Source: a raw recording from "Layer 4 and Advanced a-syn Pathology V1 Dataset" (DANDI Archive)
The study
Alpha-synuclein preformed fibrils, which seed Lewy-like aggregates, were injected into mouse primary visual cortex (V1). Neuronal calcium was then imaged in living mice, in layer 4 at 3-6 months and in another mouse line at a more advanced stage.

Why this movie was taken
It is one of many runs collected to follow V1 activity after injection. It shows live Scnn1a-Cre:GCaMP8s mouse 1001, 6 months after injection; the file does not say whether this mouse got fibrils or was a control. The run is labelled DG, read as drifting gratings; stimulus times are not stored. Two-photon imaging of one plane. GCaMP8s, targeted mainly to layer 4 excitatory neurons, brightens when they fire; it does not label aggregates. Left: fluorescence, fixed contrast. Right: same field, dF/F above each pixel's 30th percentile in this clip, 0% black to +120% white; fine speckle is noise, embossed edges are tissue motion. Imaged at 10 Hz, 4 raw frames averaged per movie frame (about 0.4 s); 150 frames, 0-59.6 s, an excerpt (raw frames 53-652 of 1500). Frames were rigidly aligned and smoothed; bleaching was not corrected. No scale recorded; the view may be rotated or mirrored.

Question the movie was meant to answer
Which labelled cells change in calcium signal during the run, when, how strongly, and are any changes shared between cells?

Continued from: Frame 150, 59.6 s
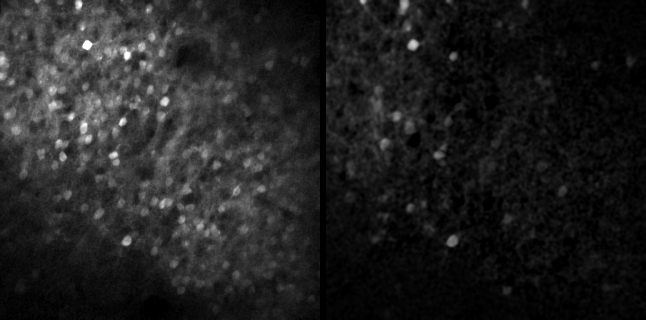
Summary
Layer 4 excitatory neurons of V1 receive thalamic input and excite one another, while unlabelled inhibitory cells normally limit their firing. Spikes admit calcium, and GCaMP8s brightens. Over this minute, most labelled neurons stayed near baseline while small, changing sets became active. A lower-edge neuron was high at 0 s, and a mid-band group followed at 4.8-8.0 s. Several scattered cells jumped together at 12.4 s, three of them again at 14.0 s, and dropped out unequally. One upper-cluster neuron stayed at the top of the scale from 19.6 to about 26 s and fired strongly again from 51.2 s; another was at the top from about 32 to 34.8 s and stayed active, with interruptions, to the end. About ten cells, mostly weak, flashed together at 36.8 s. A touching mid-band pair was active around 40 s. A slower, broad recruitment came at 52.8-54.0 s and had largely wound down by 58.0 s. Neuropil brightened repeatedly. Real tissue motion blurred the image mainly at 4.4-4.8 and 29.6-30.8 s; most other neuropil rises came in sharp frames and were often stronger on one side of the band, so they probably include calcium in axons and dendrites.

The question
The movie answers this partly. It identifies dozens of changing neurons and their timing. The strongest, such as the mid-band soma at 12.8 s and the upper-cluster neuron at 24.0 s, reached the +120% display limit, so their true peaks are uncertain. Sharing was limited: nine cells jumped in one frame at 12.4 s and ten at 36.8 s, more than expected from independently timed cells, whereas the 52.8-54.0 s group joined over about a second. Elsewhere, turnover was staggered, as the different active sets at 24.0 and 40.0 s show. Neuropil swung by roughly 10-20%, too little to explain the strong somatic signals. Responses in sharp frames with dark neuropil are most secure (12.8, 24.0 and 52.8 s); changes at 4.4 and 29.6-30.8 s are least secure. The image did not return fully to its earlier plane after either movement, so part of the turnover across them may be focus. Neither visual tuning nor an effect of fibrils can be inferred.

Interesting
First, a few neurons stay high for several seconds, far longer than GCaMP8s should take to fade after a brief burst; its decays are rapid in V1, though slower than in its faster relatives [PMC10060165]. This could mean sustained grating drive or raised excitability. I am fairly confident of prolonged firing, not of its cause. Aligning traces to stimulus times, with fibril and control mice compared blind, would test it.

Second, touching neurons can separate: one member of the mid-band pair weakened from 44.0 s, became the stronger by 50.0 s, and had yielded again by 59.2 s. Different tuning or inputs could explain this. Confidence is moderate, because signal spillover and small focus changes interfere. Neuropil-corrected traces across repeated gratings, with depth tracking, would help.

Third, the same three separated neurons, the soma touching the central neuron, the one at the far end of its branches and the one above the lower-edge cell, jumped together at 12.4 s and again at 14.0 s, perhaps as a recurring ensemble. Neuropil may also carry shared input: in superficial mouse V1 it responds to gratings more reliably than somata and is coherent over at least 200 µm [PMC5519560]. Confidence is low to moderate with so few events. Correlations over all 1500 raw frames, tested against time-shifted traces and against running or pupil records, could separate an ensemble from arousal or motion.

